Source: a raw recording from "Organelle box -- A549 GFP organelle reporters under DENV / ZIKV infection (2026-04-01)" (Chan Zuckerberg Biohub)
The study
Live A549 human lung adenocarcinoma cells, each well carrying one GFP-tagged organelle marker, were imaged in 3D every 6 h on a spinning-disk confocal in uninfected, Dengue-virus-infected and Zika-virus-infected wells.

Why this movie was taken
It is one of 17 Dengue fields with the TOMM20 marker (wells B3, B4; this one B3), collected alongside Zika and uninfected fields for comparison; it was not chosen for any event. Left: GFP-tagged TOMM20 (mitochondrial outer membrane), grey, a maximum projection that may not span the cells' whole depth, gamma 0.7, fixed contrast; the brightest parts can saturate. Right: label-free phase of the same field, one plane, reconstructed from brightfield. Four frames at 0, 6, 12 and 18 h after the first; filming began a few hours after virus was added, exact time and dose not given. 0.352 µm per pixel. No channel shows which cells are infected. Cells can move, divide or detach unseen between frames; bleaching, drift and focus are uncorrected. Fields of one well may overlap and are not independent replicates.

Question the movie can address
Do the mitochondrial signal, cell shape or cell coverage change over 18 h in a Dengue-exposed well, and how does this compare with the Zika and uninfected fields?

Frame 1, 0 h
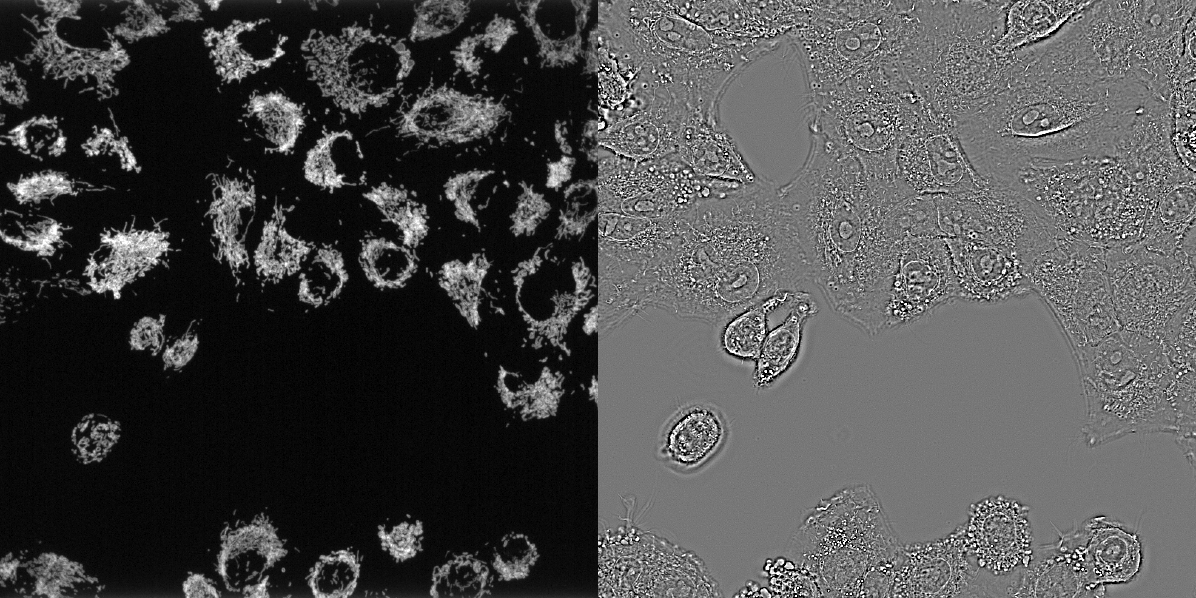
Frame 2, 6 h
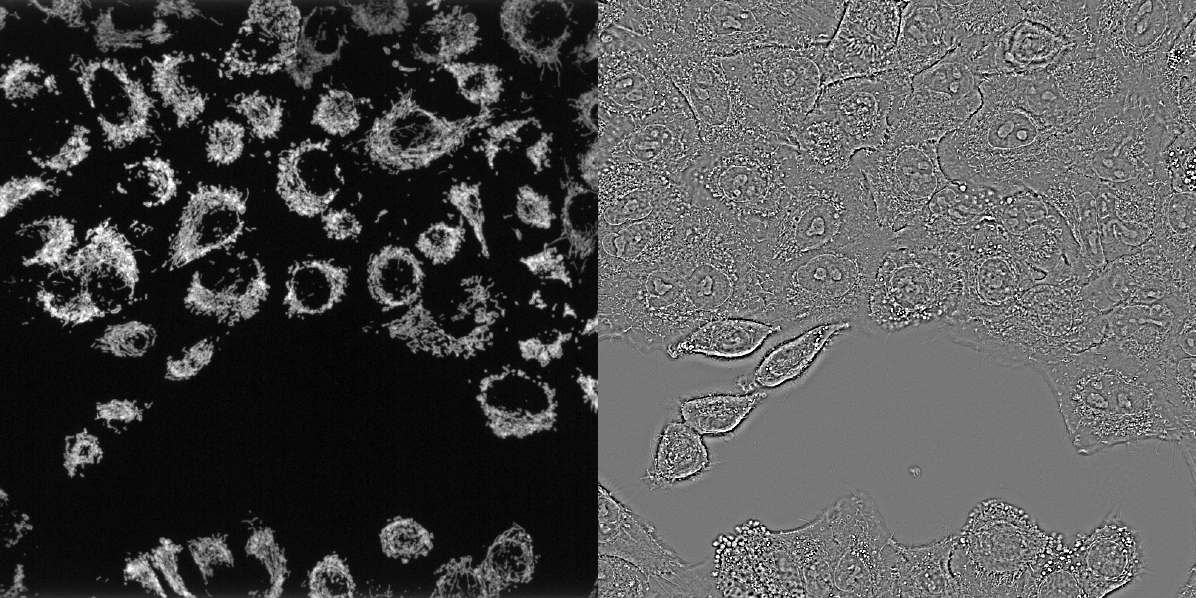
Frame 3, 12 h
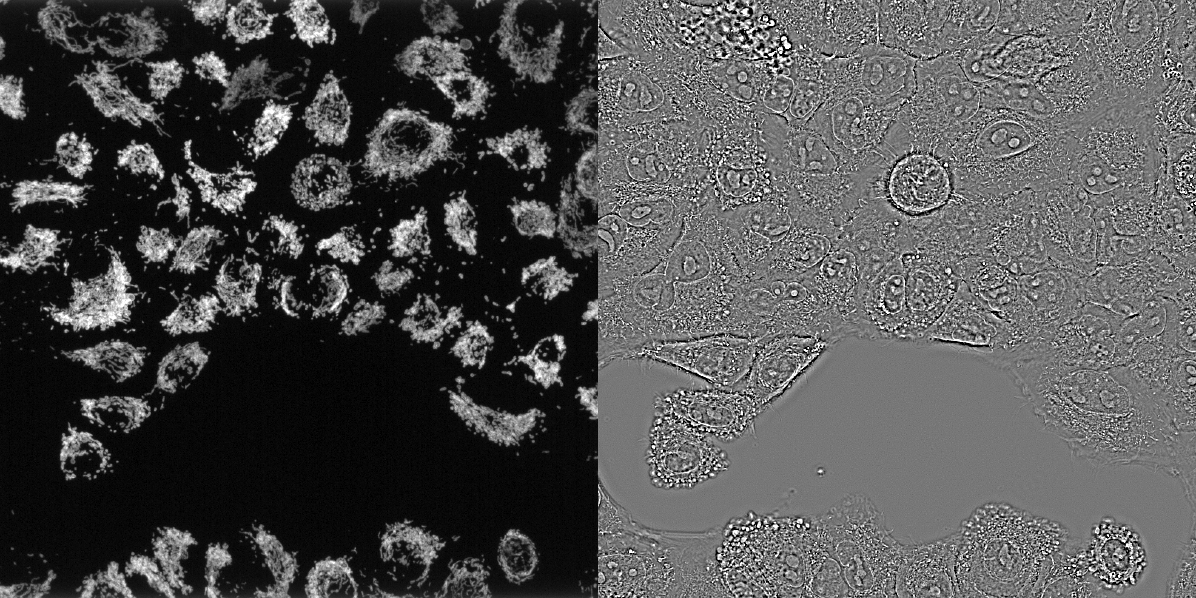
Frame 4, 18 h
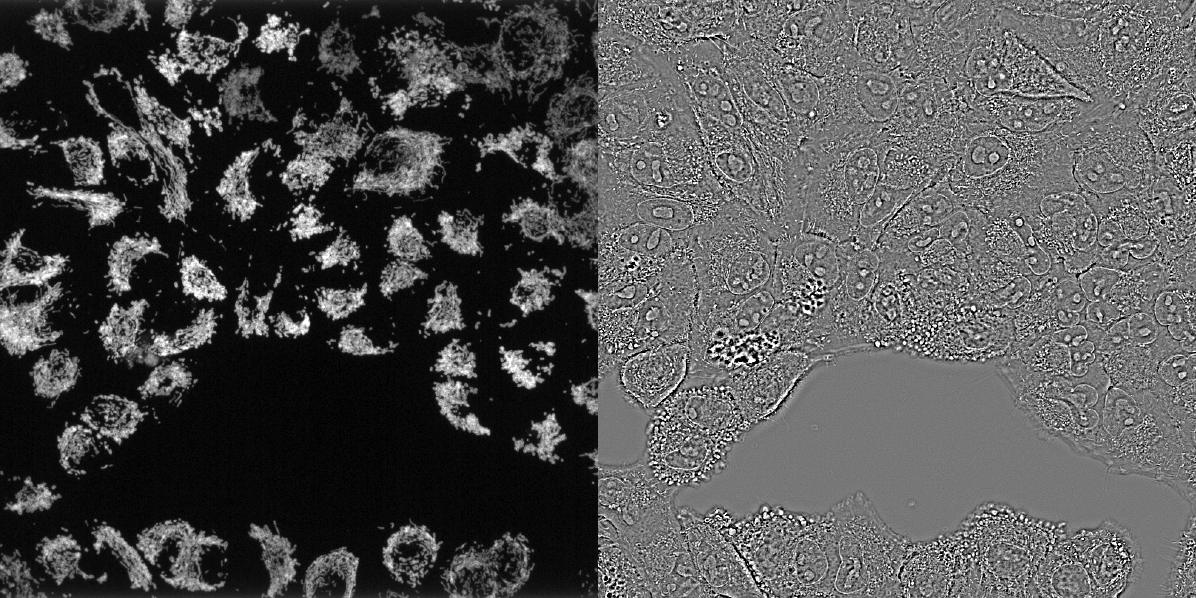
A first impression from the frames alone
Nuclei become lobed or horseshoe-shaped around juxtanuclear mitochondrial clusters. Seen: most nuclei were smooth ovals at 0 h, some were bent or notched at 12 h, and about eight were lobed at 18 h, with nucleoli in separate lobes and compact TOMM20 clusters at the indentations. Known: flaviviruses gather remodelled ER beside the nucleus, and centrosomal dynein or actomyosin forces can also fold nuclei. Inference: a perinuclear mass or pull indents the nucleus. Similar nuclei in an uninfected field mean the shape does not identify infection.

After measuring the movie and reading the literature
Lobed nuclei appear with or without Dengue
In a Dengue-exposed dish about 11 of 50 lung cancer cell nuclei looked lobed after 18 hours, some wrapped around their mitochondria, but about 10 of 75 nuclei in uninfected fields were lobed too, so nothing here points to the virus.

The tests that would decide the cause could not be run: no channel marks infection, and lamina, ER, centrosome and z-stacks are missing. The test that could be run, comparison with uninfected fields, went against a viral cause. The mitochondrial link failed in both control nuclei traced.

What is seen. At 18 h this Dengue-exposed field has horseshoe, bilobed and multi-lobed nuclei with nucleoli in separate lobes. I count 10-11 of 50 readable nuclei, against 0-2 of 22 at 0 h. The rise is suggestive only (p 0.015 to 0.32), and bent nuclei are already there at 6 h. The phase image is a single reconstructed plane, so a pair of overlapping nuclei can mimic one lobed nucleus, and changing focus can hide or reveal outlines. The GFP is a maximum projection, so mitochondria above or below could appear to lie in a concavity. Neither readily makes the continuous horseshoe outlines.

Mitochondria. In four of five chosen nuclei TOMM20 fills 0.58-0.89 of the main concavity and 0.07-0.21 of the far side, and the concave direction ranks first or second of eight. The fifth ranks sixth. Two milder uninfected nuclei rank seventh, making 4 of 7. One-sided piles also lie beside smooth ovals. The fold and the pile go together in some nuclei of this field; no wider claim holds.

Virus. With names hidden, I found lobed nuclei in 2 of 2 uninfected fields, 10-11 of 75, and 17-20 of 118 in three Dengue fields (p 0.55 to 1.0). Counts are by eye, main frames were recognisable, both uninfected fields share well B2, and cells are not independent. Zika was out of focus. A modest Dengue increase is not excluded.

Explanation. Lobing here is ordinary A549 nuclear irregularity that does not need Dengue (about 0.85). That a juxtanuclear mass moulds the nucleus is inference (about 0.5), and crowding cannot be separated from time and focus. The nearest opened paper, PMC11647624, reports vimentin in concavities of lobulated cancer nuclei and less TGF-beta-induced dysmorphia in A549 without vimentin. What is left as new is mitochondrial signal in four live nuclei. PMC8534263 finds lobing in isolated MDCK cells, which speaks against a general crowding rule. PMC13288479 shows one-sided viral clusters in A549 but no lobing in the passages read. The record does not mention nuclear shape.

Scored low: the shapes are real, the viral reading is unsupported, and the kind is known.

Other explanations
1) Dengue compartment indents the nucleus as main cause: about 0.05. For: one-sided viral compartments exist in A549 with Zika and West Nile (PMC13288479). Against: uninfected counts above; no infection label. 2) Dengue adds a modest increase over baseline: about 0.1. For: main field has the highest count, 10-11 of 50. Against: uninfected2_1 7-8 of 50, and the other Dengue fields 2-3 of 28 and 5-6 of 40. The sample cannot exclude a modest effect. 3) Overlapping nuclei: likely for one or two, about 0.05 as a general account; z-stacks needed. 4) Focus/reconstruction: under 0.03 for lobing itself, but may explain part of the apparent rise. 5) Lobing from faulty mitosis: not tested, division is unseen at 6 h spacing; compatible with the main explanation.

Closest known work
PMC11647624 (opened, passages), nearest: vimentin accumulates at the concave of crumpled or lobulated nuclei in MDA-MB-231; vimentin loss largely prevents TGF-beta-induced dysmorphia in A549. Same: shape, juxtanuclear mass, A549 in part. Differs: fixed stained cells, vimentin not mitochondria, TGF-beta not virus; microtubule and actomyosin drugs did not restore MDA-MB-231 nuclei. Left as new: only TOMM20 signal in the concavity of four chosen live A549 nuclei. PMC13288479 (opened, passages): West Nile and Zika vesicles cluster on one side of the nucleus in A549; passages read do not report lobing. PMC8534263 (opened, passages): MDCK nuclei lobulate without ZO-2 or cell contacts, also in isolated cells, which runs opposite to crowding. PMC13517270 (opened by word search, no match for nuclear deformation). PMC8725468 (not opened, abstract): TGF-beta deforms nuclei in Huh7 and others.

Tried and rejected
Withdrawn from my first version: the title saying nuclei wrap around mitochondria infected or not (uninfected traces 0 of 2), and single-value counts. My first Fisher tests used upper counts for Dengue and the lower one for uninfected2_1; a check repeats them over both ends. Not run: density- and focus-matched segmentation of all fields, because phase outlines are too weak and the archive's predicted nuclei are not in these movies. Cannot be run: infection status, lamin, ER, centrosome, z-stacks, microtubule drug. GFP is absent in uninfected2_1. Picture limit stopped overlay views of controls. Control frames at 6 and 12 h were viewed, not counted.

